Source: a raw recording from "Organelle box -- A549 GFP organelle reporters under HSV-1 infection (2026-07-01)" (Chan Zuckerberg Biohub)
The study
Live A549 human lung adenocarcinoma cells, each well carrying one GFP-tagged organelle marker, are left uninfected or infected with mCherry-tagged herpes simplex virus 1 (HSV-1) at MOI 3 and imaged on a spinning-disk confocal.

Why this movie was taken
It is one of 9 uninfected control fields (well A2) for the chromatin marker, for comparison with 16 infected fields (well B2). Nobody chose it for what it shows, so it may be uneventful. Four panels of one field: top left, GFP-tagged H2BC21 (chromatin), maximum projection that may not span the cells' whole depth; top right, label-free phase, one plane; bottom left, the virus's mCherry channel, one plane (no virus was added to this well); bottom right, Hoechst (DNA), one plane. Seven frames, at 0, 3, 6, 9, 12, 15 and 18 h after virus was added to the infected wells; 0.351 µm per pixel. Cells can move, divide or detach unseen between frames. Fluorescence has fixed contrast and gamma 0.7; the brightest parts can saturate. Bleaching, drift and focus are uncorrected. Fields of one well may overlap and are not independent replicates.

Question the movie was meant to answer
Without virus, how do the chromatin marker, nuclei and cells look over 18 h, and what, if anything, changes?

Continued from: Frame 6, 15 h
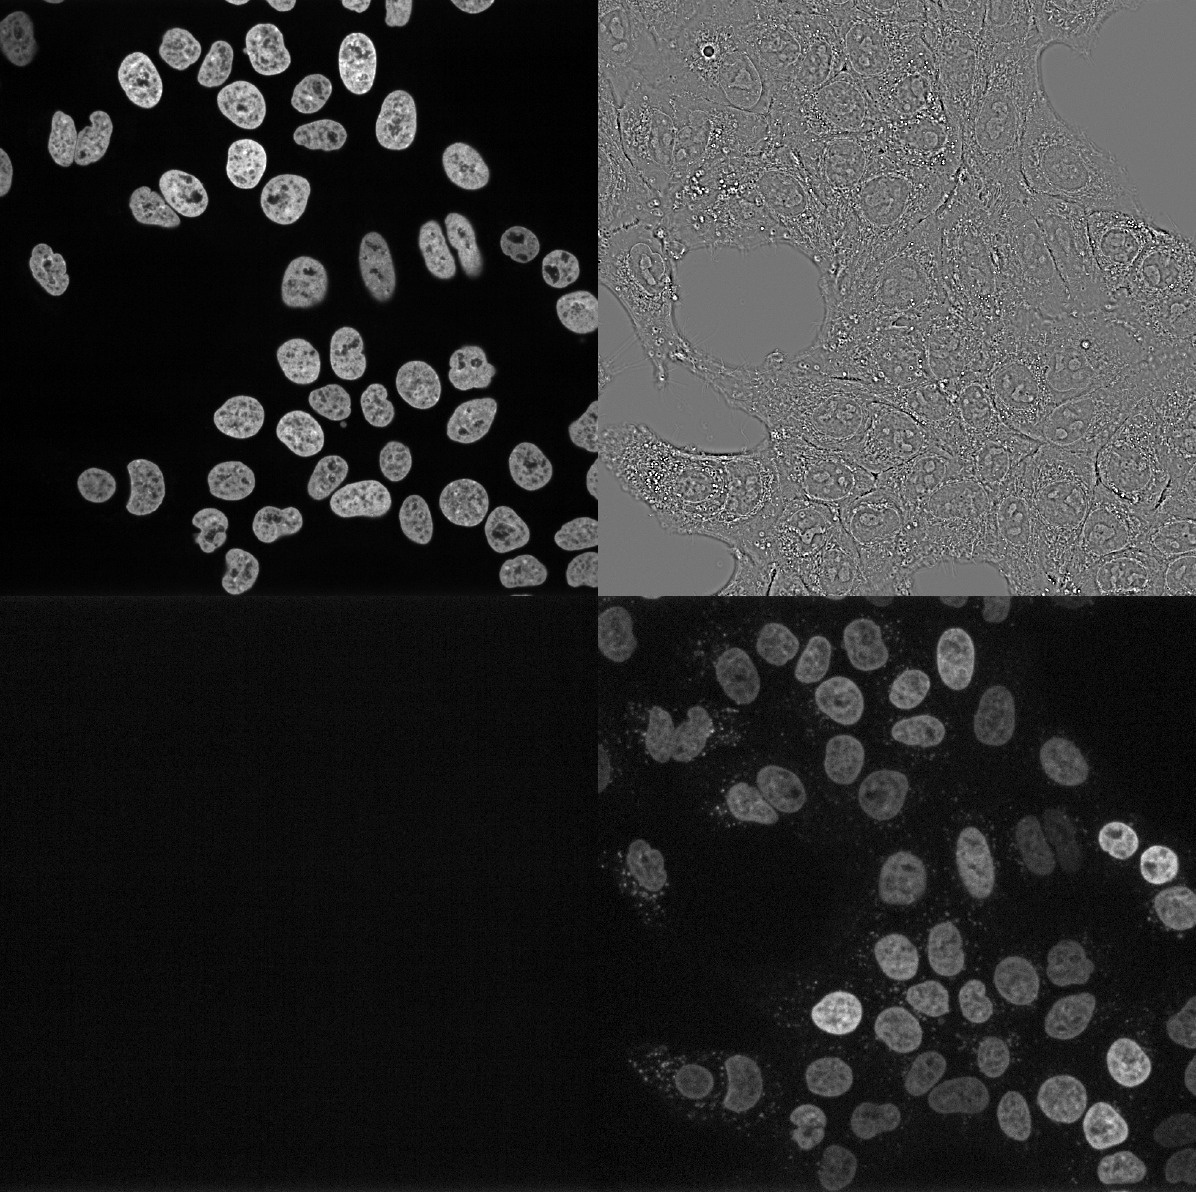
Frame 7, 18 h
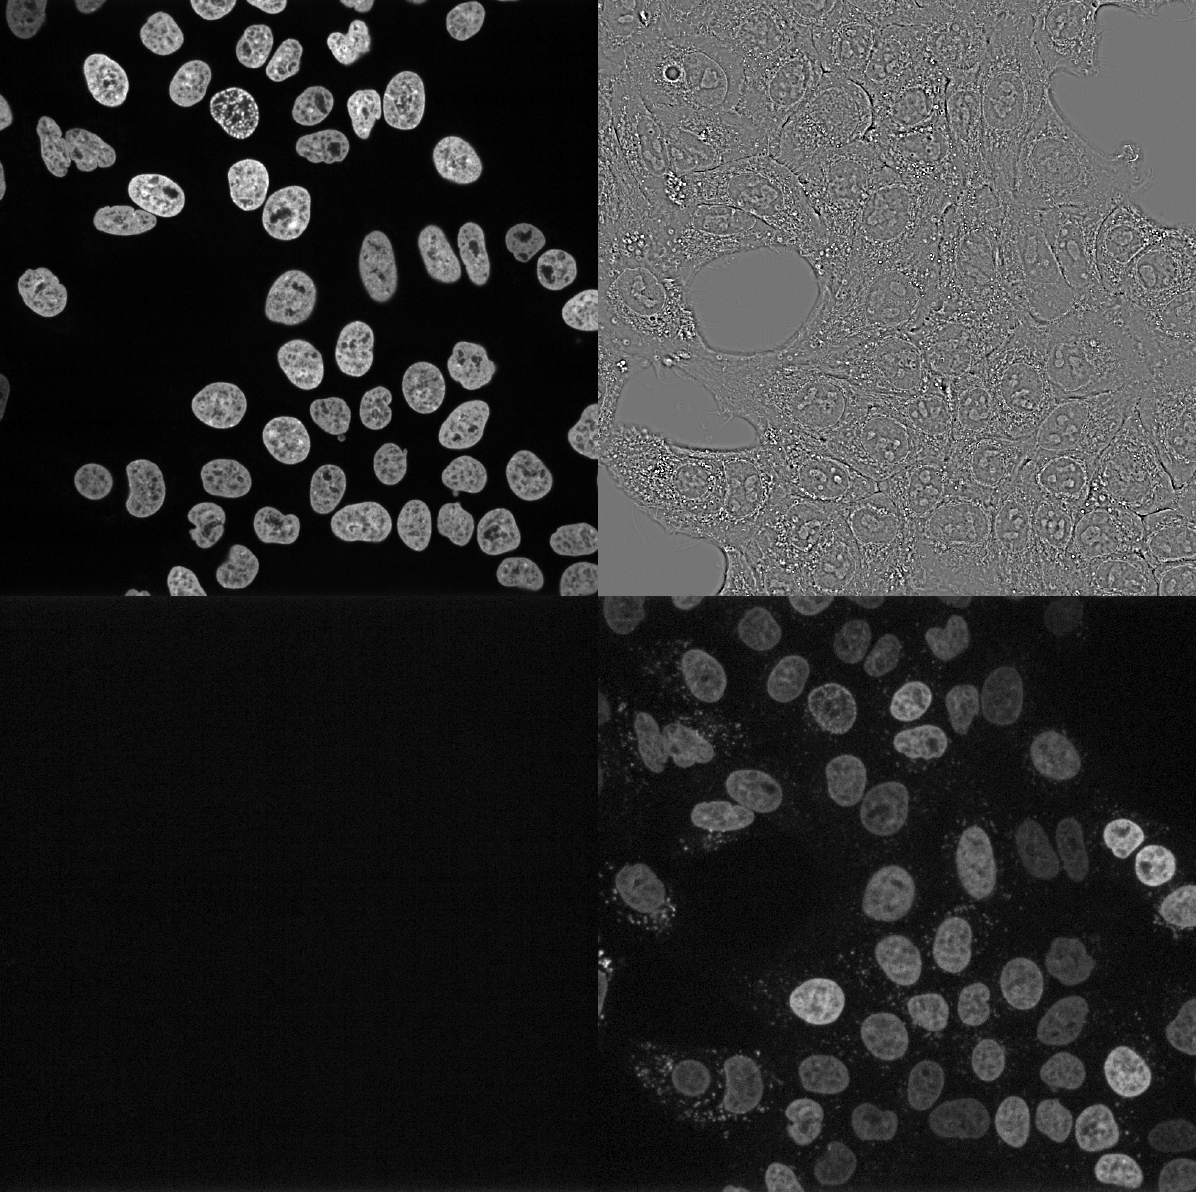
The uninfected cells are still cycling at 18 h. Near the top, one nucleus has condensed its chromatin into bright granules inside an intact outline while its cell edge rounds, so it is probably in prophase. Two large oval nuclei around it have probably divided between frames: one is replaced by two smaller neighbours, the other by two lobed nuclei that share its unusually strong H2B signal but lie about 24 µm apart. Farther down, one large round nucleus has been replaced by two smaller, mottled ones with small H2B-positive projections facing each other, perhaps remnants of a chromatin bridge.

The tiny dot of 15 h has stayed with its shifting nucleus and still stains with Hoechst, favouring a micronucleus over loose debris, and another nucleus now bears a small bud. A clear border still separates the round nucleus's Hoechst-dim daughters, so failed cytokinesis looks unlikely.

Cells keep spreading: the rounded hole has shrunk from about 1,500 to 1,000 µm², and a puncta-bearing cell entering at the left has helped enclose the lower gap. Without virus, then, chromatin condenses and reopens with division, with no sustained displacement to the nuclear edge evident.

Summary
Histone H2BC21 makes packing visible: A549 chromatin stays mottled and open in interphase, condenses for mitosis, then reopens as daughter nuclei swell. At 0 h the cells are mostly interphase; one rounded mitosis, and a probable second at the top edge, are each replaced by two nuclei by 3 h. At 6 h prophase, prometaphase and a dividing cell coexist. By 9 h all have reopened chromatin, and the large round nucleus above them has become two. Further divisions appear as paired daughters at 12–18 h, with another prophase at 18 h. Nuclei in view rise from about 40 to 60 through division and probably immigration, while cell-free area falls from about a third to a tenth of the field. Spreading cells enclose and narrow gaps at 15–18 h.

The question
Without virus, chromatin keeps its mottled interphase pattern around probable nucleoli and changes strongly mainly at mitosis, reversibly. Nuclei divide, re-expand and are often lobed; cells move, spread and crowd. I saw no sustained push of chromatin to the nuclear edge: the median ratio of H2B at the rim to the centre stays at 1.0–1.2, whereas in one infected field of the dataset it reaches about 4 by 12 h. There was no visible mCherry signal and no clear death. Hoechst brightness roughly halves by 18 h, here and in a second uninfected field, but division, efflux and bleaching are not separable. The movie answers the question clearly for these large changes: 0 and 18 h give the comparison, 6 and 9 h the mitotic cycle. It answers only partly for division rates, lineages and fine chromatin texture, given 3 h sampling, one field and varying focus.

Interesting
1. Two neighbouring cells at the right, probably the same throughout, show no division, and their nuclei stay among the brightest for Hoechst. The nuclei are not static: as the cells flatten they grow from about 85 and 100 to 140 and 170 µm², and their large dark areas match nucleoli in phase. Slow respreading with nuclear growth, or low dye efflux, fits better than an unchanging quiescent state. Confidence is moderate for persistence and growth, low for cause. Test with EdU, p21, nucleolar staining and the ABCG2 inhibitor Ko143.

2. The 6 h prometaphase cell condensed its chromosomes while broad and flat. Its probable daughters separated with a border between them, but one is lobed at 12–18 h. In other work, preventing rounding disturbs spindle assembly and segregation (PMC7423972). Flatness is clear; the link is speculative, since daughters of other divisions here are lobed too. Test with minute-scale imaging of tubulin and adhesions, relating rounding to errors.

3. An H2B- and Hoechst-positive dot, about 2 µm across, persists beside one probable daughter of the other 6 h mitoses at 15–18 h, and another bears a bud at 18 h. The dot was not evident at 9 or 12 h, so late nuclear budding competes with a micronucleus from mitosis that was hidden until then. Confidence is moderate that it holds DNA, low for its origin. Test with lamin B1, centromere and γH2AX staining, with and without Hoechst illumination.

